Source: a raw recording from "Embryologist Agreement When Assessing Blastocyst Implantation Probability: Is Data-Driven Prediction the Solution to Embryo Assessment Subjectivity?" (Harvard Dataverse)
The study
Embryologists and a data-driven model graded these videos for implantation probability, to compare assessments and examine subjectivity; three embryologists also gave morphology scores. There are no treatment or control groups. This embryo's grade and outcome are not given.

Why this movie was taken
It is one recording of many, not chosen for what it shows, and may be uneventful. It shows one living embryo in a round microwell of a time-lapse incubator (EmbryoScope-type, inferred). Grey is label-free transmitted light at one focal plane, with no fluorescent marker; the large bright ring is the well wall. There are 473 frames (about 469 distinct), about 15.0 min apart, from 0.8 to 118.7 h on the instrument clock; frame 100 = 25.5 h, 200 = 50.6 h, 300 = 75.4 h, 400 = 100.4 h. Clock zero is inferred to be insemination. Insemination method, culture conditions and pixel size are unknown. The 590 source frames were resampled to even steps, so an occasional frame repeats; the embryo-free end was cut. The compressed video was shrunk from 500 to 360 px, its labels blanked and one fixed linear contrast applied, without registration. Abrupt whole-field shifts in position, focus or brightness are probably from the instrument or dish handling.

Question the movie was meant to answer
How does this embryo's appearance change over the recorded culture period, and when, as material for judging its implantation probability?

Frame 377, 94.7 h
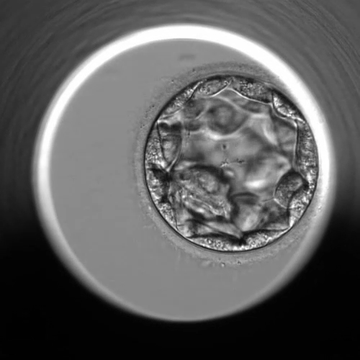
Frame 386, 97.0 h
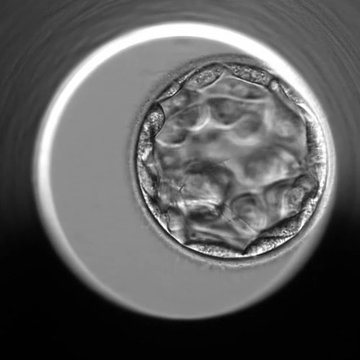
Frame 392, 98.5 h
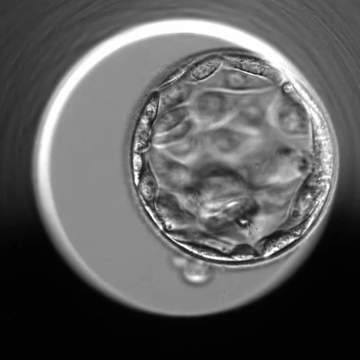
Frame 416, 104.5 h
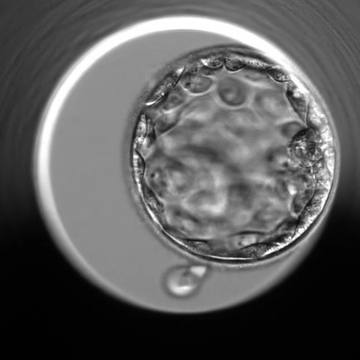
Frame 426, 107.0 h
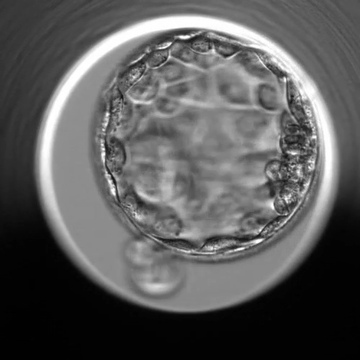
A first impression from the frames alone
A cell band across the cavity loses its bridge, and cell groups later lie at both ends: possible partition of inner cells. Seen: a band of cells crosses the young blastocyst at 88.2-91.7 h. Its visible bridge is gone by 93.7 h, leaving a clump on one wall and a rounded cell on the opposite wall at 94.7-95.0 h. A granular group is distinct on that opposite side from about 101 h and by 107 h is a row of rounded cells, while a blurred dome remains at the first site. Inference: expansion may have torn one inner population in two, so the side-wall group could be stranded inner cells and not only fragments or dying cells. Splitting of the inner cell mass is one proposed origin of monozygotic twinning, which gives this alternative weight. The rounded cell at 95.7-96.2 h flattened into the wall, and continuity from it to the clump is not shown. Poorly integrated or degenerating cells remain at least as likely.

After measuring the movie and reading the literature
Inner cells let go of opposite blastocyst wall
In this one human embryo, cells stretched across the new cavity visibly separate from the far wall between two frames as the cavity widens; where the grainy cells seen later on that wall came from could not be traced, and no second embryo-forming group is seen.

The tests that would show a partition of the inner cells, lineage markers and unbroken tracking in focal stacks, cannot be run on this movie; tracking by eye failed. The twinning reading is therefore not supported.

What is seen, once in one embryo: when the cavity opens, inner cells form a band from the left wall to the right. As the blastocyst grows, the right end tapers to a point touching one cell on the far wall, then is visibly apart between frames 368 and 369, about 92.5 h. Texture over the bridge falls from 23.6 to 12.4 in that step while the dome stays level (16.2, 17.3). The first reader's sequence holds, about an hour earlier than stated. Limits: the measured region did not move with the embryo, its texture partly recovers at 379-381 as other structures enter, and a blurred line between the sides at frames 387-390 may be a contact surviving below focus. One plane cannot exclude that. That expansion pulled the contact apart is inferred from timing.

The cell left on the far wall rounds up, then flattens with a visible nucleus, as a wall cell would. About seven hours after the separation a flat cell there is replaced by a blebby granular one at frame 397; another granular lump bulges nearby at 403. The change at 397 could be a division, a dying cell or a focus shift, and identity is lost there. After a collapse at about 103 h there is a row of rounded bodies, later a dark remnant. Failing wall cells, perhaps with old debris, fit best. The sector held debris until about frame 340, but texture at 386-400 does not single it out, so persistence is not shown. Against this reading, the row looks like whole cells, and the stranded cell kept the same sector, so a contribution from it is not excluded. No second compact inner mass is seen.

Of three other movies, two form clear blastocysts. Both have inner cells spanning the young cavity; in one the mass clearly withdraws to a single group without a visible clump, the other leaves focus. Two embryos give no rate.

The dataset record does not mention this, and the source paper could not be opened. The nearest paper opened, a review, describes cavitation or collapse separating loose inner cells; a blastocyst with two inner masses has been sequenced, and strings to the far wall are common. What remains new is the timing of one separation, not evidence of twinning.

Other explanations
Main source of the clump (shares are judgement, not measured):
A. Debris trapped under the zona alone (~25%). For: same sector, granular. Against: whole-looking bodies bulge inward; texture does not mark the sector at 386-400.
B. Degenerating or dividing trophectoderm alone or with debris (~55%). For: a wall cell becomes blebby at 396-397; a lump grows from the wall at 403. Against: no death marker; focus shift possible.
C. Stranded inner cell or cells (~17%). For: the rounded cell separates from the band, lies inside an outer layer at 373-382 and keeps its sector. Against: it flattens like a wall cell; the track fails at 396-397; the main lump is at ~0 deg.
D. Two inner cell masses capable of twinning (~3%). Against: 0 second compact domes seen.
Separately, E. Bridge loss is a projection or focus effect (~15%): one focal plane, dome drifting below it, blurred line at 387-390. Against: dome and right-cell texture do not fall across 368-369.

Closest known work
Nearest: PMC11532623 (passages read), a review of twinning. Same: cavitation and collapse/re-expansion can separate a loosely connected inner cell mass (citing Payne 2007, Mio 2008). Differs: concerns two or more inner groups; here no second compact group. Left as new: only the timing of one separation in one embryo.
PMC4682124 (passages read): one day 6 human blastocyst with two inner masses, sequenced. Same: two sites in one blastocyst. Differs: molecular identity there, none here.
PMC9366165 (passages read) and PMC10366360 (passages read): strings from inner mass to mural wall; in the second, 169 of 208 blastocysts, thick in 41. Same: such connections are common. Differs: here a tapering cell band and its release.
PMC13059644 (passages read): fragmentation of inner mass or trophectoderm and collapse in 1,182 embryos. Differs: no tracking of a clump.
PMC8356461, PMC7539487 (human) and PMC7813684 (bovine) (search openings only): debris or expelled cells kept within the zona; fits the debris rival.
Payne 2007 was not available to open.

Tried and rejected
Automatic circle fit: unreliable before frame 342 and after about 420; kymograph centres set by hand, final centres not re-checked by overlay. Debris continuity by rim texture: negative at 386-400 (16.1-16.2 right, 18.7-17.4 left). Tracking by eye through 383-404: failed at 396-397. Repeated frames: only 370 and 372. The bridge region was not moved with growth, and no matching texture measurement was made in the other movies. Searches on tethering and release and shed cells gave nothing closer.
Could processing have produced it? The movie is one compressed plane, shrunk to 360 px, unregistered and resampled. Resampling and repeats do not make the 368-369 step. A single plane could make a connection look broken by leaving focus (rival E), and could make the abrupt change at 396-397.

